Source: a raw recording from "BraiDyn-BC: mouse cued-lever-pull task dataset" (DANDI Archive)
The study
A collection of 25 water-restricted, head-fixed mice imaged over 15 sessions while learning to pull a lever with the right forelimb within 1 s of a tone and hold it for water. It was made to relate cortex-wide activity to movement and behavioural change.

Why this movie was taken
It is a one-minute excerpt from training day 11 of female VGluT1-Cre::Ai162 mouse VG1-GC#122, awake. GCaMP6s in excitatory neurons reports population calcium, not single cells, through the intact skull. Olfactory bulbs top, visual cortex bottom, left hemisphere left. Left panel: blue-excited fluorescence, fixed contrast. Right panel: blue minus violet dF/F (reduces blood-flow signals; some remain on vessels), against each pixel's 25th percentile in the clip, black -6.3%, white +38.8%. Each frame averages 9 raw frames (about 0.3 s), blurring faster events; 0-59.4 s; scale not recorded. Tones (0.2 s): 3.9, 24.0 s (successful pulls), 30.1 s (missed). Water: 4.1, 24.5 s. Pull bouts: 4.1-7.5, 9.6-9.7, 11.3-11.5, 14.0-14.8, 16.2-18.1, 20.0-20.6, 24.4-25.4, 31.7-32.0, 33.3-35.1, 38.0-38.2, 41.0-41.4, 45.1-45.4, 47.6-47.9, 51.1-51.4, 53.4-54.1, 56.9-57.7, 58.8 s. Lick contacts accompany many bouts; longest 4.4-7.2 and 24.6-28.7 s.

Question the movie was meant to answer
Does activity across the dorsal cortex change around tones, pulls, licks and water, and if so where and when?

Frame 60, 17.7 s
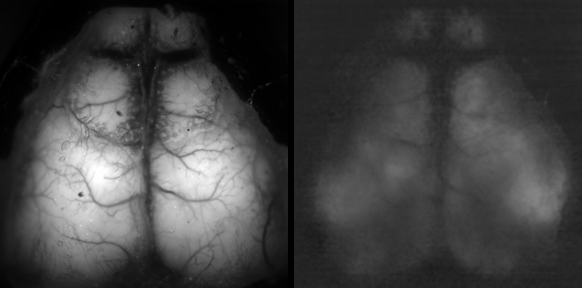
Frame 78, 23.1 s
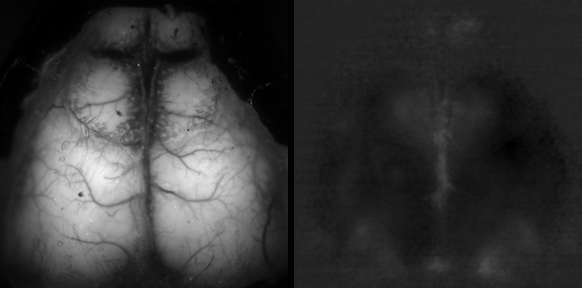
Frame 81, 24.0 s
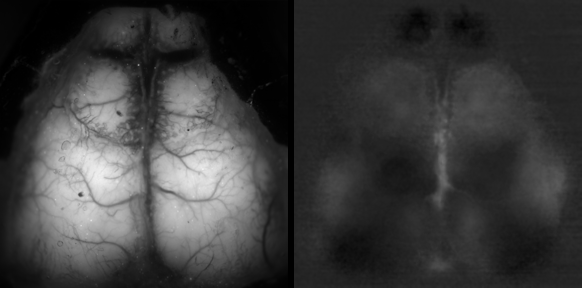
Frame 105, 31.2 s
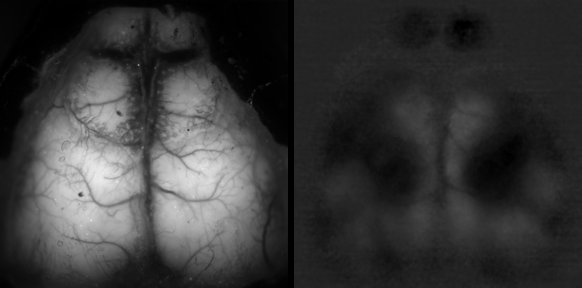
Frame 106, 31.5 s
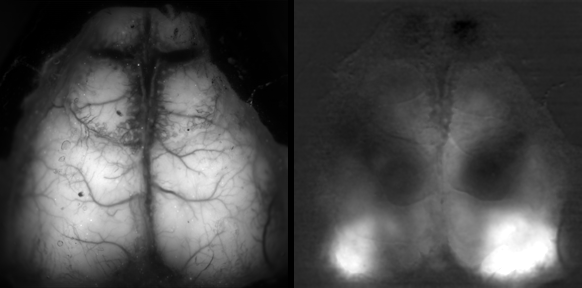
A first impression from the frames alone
Six abrupt, stereotyped bilateral frontal-lateral bursts that neither tone nor pulling explains. Seen: the same map recurs near 17.1, 23.4, 33.3, 45.0, 53.4 and 55.8 s, reaching roughly 30% or more at several peaks and largely decaying within about 0.6-0.9 s. Two bursts have no pull (23.4, 55.8 s), one falls mid-pull (17.1 s), and many pulls have none. Known: some GCaMP6 mouse lines show bilateral interictal-like events in similar areas, though the tested VGluT1-driven Ai95 mice did not (PMC5604087); this mouse carries Ai162. Inference: either a stereotyped unlogged facial or whisking act, or hypersynchrony that would contaminate movement-triggered averages. Each burst occupies one or two averaged frames, so its true width and spread are hidden.

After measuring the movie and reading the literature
Six brief frontal-lateral flashes, cause not settled
In one minute of one mouse's recording the front and sides of the cortex flashed together six times, three of them as a lever pull began; similar maps appear in other recordings, but it is untested whether they are sudden movements or the seizure-like events known from some calcium-indicator mouse lines.

The cause cannot be told from these data: no field potential, face video, pupil, fine movement trace or unaveraged frames were available. What is seen is firm for one clip.

Six times in a minute, frontal and lateral cortex of both hemispheres lit up together and had mostly faded within 0.6 s. All six events appear equally in the unsubtracted blue fluorescence and are not explained by saturation or by an image shift of at most 0.16 pixel, although the shift steps do coincide with them. Their maps match (r 0.83-0.97), and their frontal prominences, 21-38%, stand apart from a next value of 10.3%. Nine-frame averaging cannot create such peaks but hides their true width and order. The clip is about 3% of the session, so the rate and the gap may not be general.

The map recurs in 3 of 5 other movies (8 events), including two other mice; it is absent in #124 and in #122 before training. The isolated brief cluster is seen in 1 of 6 movies: day 14 of the same mouse has wider events.

Relation to behaviour: 0 of 3 tones is followed by a burst within 2 s. Three of six bursts begin at a pull onset, one is mid-pull, two have no pull, and at least 13 of 17 pull bouts have no burst. In this clip alone the coupling is not significant (p=0.065-0.21). Adding day 14 gives 6 of 9 against 2.4 by chance (p=0.018, post hoc). In #130 it is 1 of 3 and in #99, at rest, 0 of 2. So 'pulling explains none of it' is too strong, but coupling is only suggested. Load-sensor bins holding bursts are, if anything, low (0.78 against 1.01, p=0.10).

Steinmetz and colleagues (PMC5604087, opened) describe large, brief, bilateral antero-lateral flashes as interictal-like. This clip resembles them in every respect it can show, but not in visual cortex, where two flashes are as large and one event starts. Their tables contain no Ai162; VGluT1-driven mice were clean with Ai95 (0/7) and affected with tTA and Ai93 (1/5). The source paper says its animals lack such activity, in a supplement I could not see; Daigle 2018, on this reporter, was not readable.

I put abrupt normal movement at about 52% and hypersynchrony at about 35%. New at most: one Ai162 clip with look-alike events. The public 30 Hz frames and 100 Hz face video of this session can decide much of it.

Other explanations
B (about 35%): interictal-like hypersynchrony. For: it has the properties of PMC5604087 events that this clip can show: large (>10% dF/F), brief against other peaks, antero-lateral, bilateral, stereotyped, 0.10 Hz (6 in 59.7 s, at the low edge of about 0.1-0.5 Hz), separate in prominence against width. Same Cre driver with tTA and Ai93: 1 of 5 mice; Ai162 carries its own tTA2. Against: no field potential; the <200 ms duration quoted for mouse interictal spikes and the refractory spacing cannot be tested at 0.3 s per frame; in that paper events are usually weak or absent in visual cortex, whereas this clip has equal visual flashes and V1 leads one event; the separated cluster is in 1 of 6 movies and day 14 of the same mouse has wider events; the authors report no such activity. Pull coupling does not exclude B: a discharge could jerk the limb, or movement could trigger it.

C (about 9%): arousal or startle-like transition without a particular movement. For: two bursts with no pull in low-load bins. Against: short and regionally fixed; olfactory-bulb signal dips at some bursts and not others. Pupil untested.

D (about 4%): motion, haemodynamic or processing artefact. Against: present in unsubtracted blue, shift at most 0.16 px, regional map. For: the shift steps coincide with the bursts.

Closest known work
Nearest opened: PMC5604087. Same: large, brief, bilateral, antero-lateral flashes found by prominence and width. Differs: mainly Emx1/Ai93 lines, checked with field potential, no Ai162 in its tables. Slc17a7-Cre;Ai95 0/7 but Slc17a7-Cre;Camk2a-tTA;Ai93 1/5, which the first reader omitted. What is left as new: only that one VGluT1-Cre::Ai162 clip shows events that look alike, and that some start with pulls.
PMC12307678 (source, opened): states its animals lack such activity.
PMC6086366 (Daigle 2018; tried, not in the open collection): cited by the source for this; may already cover Ai162.
PMC13326863 (opened): spontaneous whisking with whole-body twitches; auditory cortex, no dorsal map.
PMC7324787 (opened by word search): Slc17a7;tTA;Ai93 behaviour; the search returned nothing on epileptiform events.
PMC10998915 (not opened): GCaMP6s in dentate gyrus and seizures.

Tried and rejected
Rejected: artefact of violet subtraction, saturation, repeated frames; image motion is too small for averages over regions tens of pixels wide. Not upheld: a consistent olfactory-bulb dip. Not established in the main clip: coupling to pulls (3 of 6, p=0.065-0.21); it rests on post hoc pooling. Not established: repeat of the brief, separated cluster in the same mouse on day 14. Not testable here: true width, onset order, refractory spacing, face, pupil, field potential, whole-session rate. Between-mouse map correlations use a hand-set bounding-box warp and are approximate.

